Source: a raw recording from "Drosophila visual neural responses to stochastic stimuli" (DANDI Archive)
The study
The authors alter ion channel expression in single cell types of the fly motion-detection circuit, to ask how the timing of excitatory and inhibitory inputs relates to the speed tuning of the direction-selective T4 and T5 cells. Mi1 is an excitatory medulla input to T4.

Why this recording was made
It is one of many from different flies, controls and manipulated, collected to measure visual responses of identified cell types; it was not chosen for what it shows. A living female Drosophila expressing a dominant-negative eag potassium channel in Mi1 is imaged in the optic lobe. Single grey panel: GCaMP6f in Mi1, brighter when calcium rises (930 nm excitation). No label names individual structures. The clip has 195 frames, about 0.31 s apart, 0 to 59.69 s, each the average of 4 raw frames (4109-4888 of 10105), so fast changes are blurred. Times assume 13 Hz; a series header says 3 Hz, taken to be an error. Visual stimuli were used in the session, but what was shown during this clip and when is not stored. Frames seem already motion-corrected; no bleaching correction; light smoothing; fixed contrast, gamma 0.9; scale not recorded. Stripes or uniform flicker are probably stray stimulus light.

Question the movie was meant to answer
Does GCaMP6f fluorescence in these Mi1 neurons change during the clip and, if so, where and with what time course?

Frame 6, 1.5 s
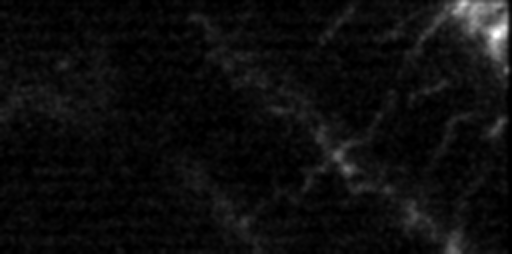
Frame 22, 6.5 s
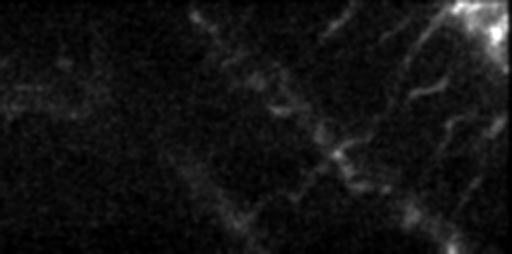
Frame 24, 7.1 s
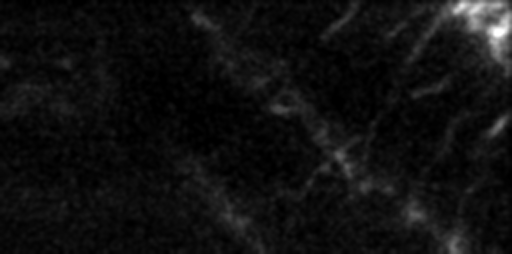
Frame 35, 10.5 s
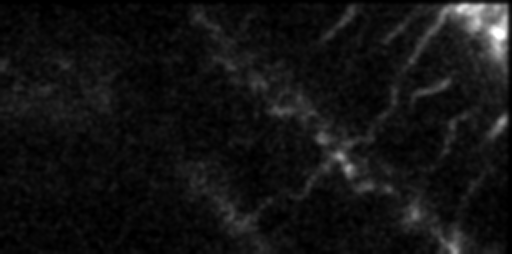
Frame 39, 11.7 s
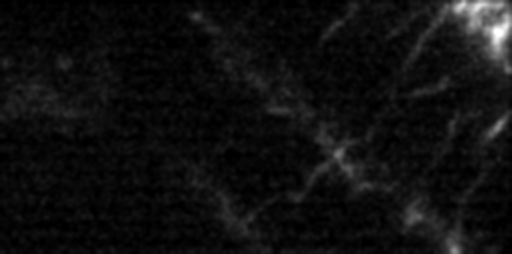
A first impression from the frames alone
Mi1, an ON cell, loses GCaMP6f signal for the whole of each of six stripe epochs and regains it after each one. Seen: in six stripe epochs (about 1.2-5.5, 11-16, 21-26, 32-36, 41-46 and 52-56 s), arbors fall by about 30% and neurites by about 40%, then recover when the stripes stop. On the cycle average the fibres keep their width and position, and the background and the diffuse patch do not follow. Known: Mi1 calcium rises to brightening and can fall below rest when L1 depolarizes; GABAergic C2 feedback also suppresses it. Inference: a sustained net fall in Mi1 calcium lasting seconds, more than a brief filtered response would give. Candidates are a darker scene, or surround or feedback inhibition recruited by a changing pattern. The dominant-negative Eag need not be involved, because a control fly also dims, though less.

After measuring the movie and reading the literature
Mi1 brightens in flicker, rests at probable grey
The calcium signal of these fly visual neurons really does alternate every five seconds, but the low phases are most likely rest on a nearly steady grey screen and the high phases an ordinary response to flicker, so no active suppression is needed to explain them.

The alternation is real: Mi1 fluorescence is lower in 6 of 6 stripe epochs of the main movie, in all ten Mi1 regions measured, while the diffuse patch stays flat (1.00) and the images do not shift (0.04 px). It repeats in 3 of 5 other movies opened. Of the other two, one eagDN fly shows it in only 4 of 6 cycles (p=0.11) and one control has no stripe cycle. One control fly shows it, at 10%.

The stimulus log is missing, so the cause is inferred. Still, the reading as a loss of calcium is most likely the wrong way round, because it takes the high level as rest. In 5 of 5 recordings with the cycle, stray light in the stripe epochs varies 10-20 times less between frames than in the other epochs, apart from a narrow line near 180 Hz, which suggests a display refresh. A second recording of the same fly begins with dark and white steps that calibrate this light: dark 23, white 159. Its stripe epochs average 88, near the midpoint, and their fluctuation above that of a steady grey is only about 6% of the flicker's. So the stripes are probably grey rest between bouts of a fluctuating stimulus.

Why would flicker raise mean calcium at a similar mean light? In that recording, a white step adds about 257 units at its peak above the stripe level, while darkness removes about 66; a full light-dark cycle with the same mean leak averages 190, above the stripe level of about 170. An ON-rectified signal would thus rise during flicker and relax on grey. This was measured in one fly only. Inhibition is not required, but was not tested.

Several results do not fit neatly. The stripe line's phase showed no clock-like advance; residual variance in stripes is above that of steady grey; the stripe level itself decays within an epoch; steady white after 1.5 s lies slightly below it; calcium in flicker stays high even after dark frames; and background is a few per cent lower in stripes with a stricter mask. A fine pattern of constant total light during stripes also remains possible.

Mi1's ON calcium response and return to baseline are published (PMC13211874). The source paper could not be opened. Three of four eagDN recordings show larger modulation than the single usable control, but one eagDN fly does not, so a channel effect cannot be judged. The finding is most likely an ordinary visual response read upside down.

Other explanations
1. Active suppression by surround or C2 feedback in stripe epochs. For: signal falls after stripe onset; C2 reduces Mi1 gain. Against: little stimulus variation in stripes, and in 324 the stripe level lies above darkness. The inhibition itself was not tested. About 0.07.
2. Darker scene in stripes. For: background 1-3% lower, or 2-9% lower with the stricter mask, which may include scattered Mi1 light. Against: in 324 near mid-grey. About 0.04.
3. Stripes carry a fine pattern of constant total light, or very fast flicker. Stray light alone cannot exclude this. About 0.07.
4. Motion, focus, leak or display artefact. Against: a check. About 0.02.
5. An eagDN effect. Not the sole cause, as the one usable control shows the dip (0.90, 5 of 5 cycles); its effect on size cannot be tested with one control.

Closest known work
Nearest: PMC13211874 (opened). Same: Mi1 with GCaMP6f gives a transient ON rise, a plateau, and return to baseline at light-off; C2 silencing raises the peak. Differs: flashes and ternary noise, no mean calcium compared between flicker and grey. PMC8891015 (opened): Mi1 voltage correlates positively with luminance in white noise; voltage, no mean offset. PMC6079023 (opened): driving L1 lowers Mi1 calcium ex vivo; optogenetic. PMC8967382 and PMC11450186 (seen in search, not opened): luminance gain. Left as new: only the measured mean offset between epochs, an expected consequence of a rectified ON response.

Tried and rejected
Drift and focus: rejected. Darker scene: unlikely, not excluded to within a few per cent. Phase advance of the stripe line as proof of a display clock: failed (R 0.07-0.19). Bright/dark-frame asymmetry to isolate ON events: unclear at 0.3 s sampling. Correlation of Mi1 with background as a response measure: ambiguous, since same-frame correlation of changes is also present in stripe epochs (0.24-0.45) and may be residual leak or scatter. Stripe line power alone as a marker of grey: checked against steady white (9.05e5 against 3.3e4).

